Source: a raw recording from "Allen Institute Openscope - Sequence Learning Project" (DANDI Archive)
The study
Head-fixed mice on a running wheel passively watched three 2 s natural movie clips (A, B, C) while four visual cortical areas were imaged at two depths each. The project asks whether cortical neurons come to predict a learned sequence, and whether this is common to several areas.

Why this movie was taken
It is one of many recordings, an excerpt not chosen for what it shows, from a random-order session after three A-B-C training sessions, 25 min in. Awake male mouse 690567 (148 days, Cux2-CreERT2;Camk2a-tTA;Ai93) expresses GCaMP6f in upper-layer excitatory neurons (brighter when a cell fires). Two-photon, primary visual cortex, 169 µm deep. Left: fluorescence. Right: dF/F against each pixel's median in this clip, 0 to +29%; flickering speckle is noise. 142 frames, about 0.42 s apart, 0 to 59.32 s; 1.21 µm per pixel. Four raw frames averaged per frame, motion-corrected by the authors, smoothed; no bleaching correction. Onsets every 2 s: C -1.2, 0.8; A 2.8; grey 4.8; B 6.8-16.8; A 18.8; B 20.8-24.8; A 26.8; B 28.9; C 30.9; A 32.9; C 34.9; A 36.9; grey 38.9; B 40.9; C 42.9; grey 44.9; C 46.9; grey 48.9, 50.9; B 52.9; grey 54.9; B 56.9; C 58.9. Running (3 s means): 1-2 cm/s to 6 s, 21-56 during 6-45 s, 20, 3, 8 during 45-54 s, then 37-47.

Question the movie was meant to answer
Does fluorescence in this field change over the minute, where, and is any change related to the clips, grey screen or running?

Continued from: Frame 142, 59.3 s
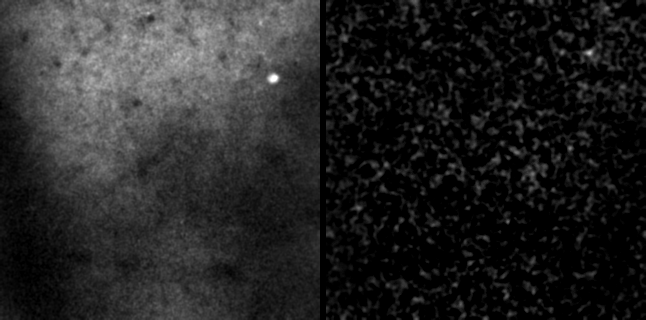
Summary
Layer 2/3 excitatory neurons in this V1 field combine visual, local and arousal-related input, and GCaMP6f reports their recent spiking as calcium entry. Activity stayed sparse: a few somata or processes lit at a time, mostly for under a second or two, and then others took over. Much of this turnover repeated. One soma fired just after clip B began in 11 of 13 showings, others followed at about 0.8 and 1.5 s into B, and a lateral-edge soma fired 0.5-1.0 s into A in all five showings. Separate cells marked the end of A (4 of 5) and the end of C (4 of 6). One cell fired in all six grey screens, once weakly, and hardly ever during clips. Most dimmed within one or two frames, as expected after a few spikes (GCaMP6f half-decay can be near 140 ms, PMC4177405).

The very bright neuron showed no excess until late. At 50.1 s, in grey and as running slowed, its soma and dendrites lit together, probably in a burst; the dendrites had faded by 51.3 s and the soma by 54.7 s. About two seconds before, at 48.0 s, at least five other cells had flashed together in C. The diffuse signal rose and fell throughout, in step with the clips.

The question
Yes, fluorescence changes over the minute, in two ways. Single cells light at separate places, shown by the compact sites at 17.7 and 37.4 s, the grey cell at 39.5 s and the whole neuron at 50.1 s. The diffuse signal swings by about 5% either way across most of the field, typically recovering early in B and dropping around its end (18.5, 42.5, 54.7 s).

Both follow the clips. For most recurrent cells, clip and phase explain more of the trace than in time-shifted versions, and repeats at different phases without loss of focus argue against movement. Running is a weak guide: its correlation with the diffuse signal is only 0.27 over twenty 3 s bins. The diffuse profile over the clips also recurs in four other recordings of the dataset (correlation 0.68-0.91), two of them with the mouse motionless. Overall the swing is almost twice as large in bright as in dim tissue, so neuropil probably contributes, but some jumps are nearly uniform and leaked screen light may add to it. The 48.0 s joint flash and 50.1 s burst came as running slowed, once each, so a link to state is possible but unproven. Learned prediction is not tested here.

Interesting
1. The bright neuron's burst filled its dendrites, which dimmed before its soma, and the soma then held a plateau until 53.0 s. This could be backpropagating spikes with faster dendritic clearance and continued somatic firing, released by a state change. I am confident of the activity, not its cause. Its brightness, clipped in this display so that a dark nucleus could not be seen, could also mean indicator overload. Test with more running stops, unclipped imaging of the nucleus and targeted electrical recording.

2. One cell responds to grey screens after A, C and grey alike, at rest or running. An OFF or uniform-field preference, or release from suppression by the clips, is likelier than a signal that one trained clip is missing. I am confident of the repeats. Test with greys of different luminance and duration.

3. The A cell fired after both B and C, the B-onset cell after A, B and grey, and the late-B drop preceded A, C and grey. This favours present content over expectation of the trained order. I am confident for the cells, less sure how much of the diffuse drop is neural. Test with the laser off, eye and pupil tracking, and B shown in scrambled frame order.

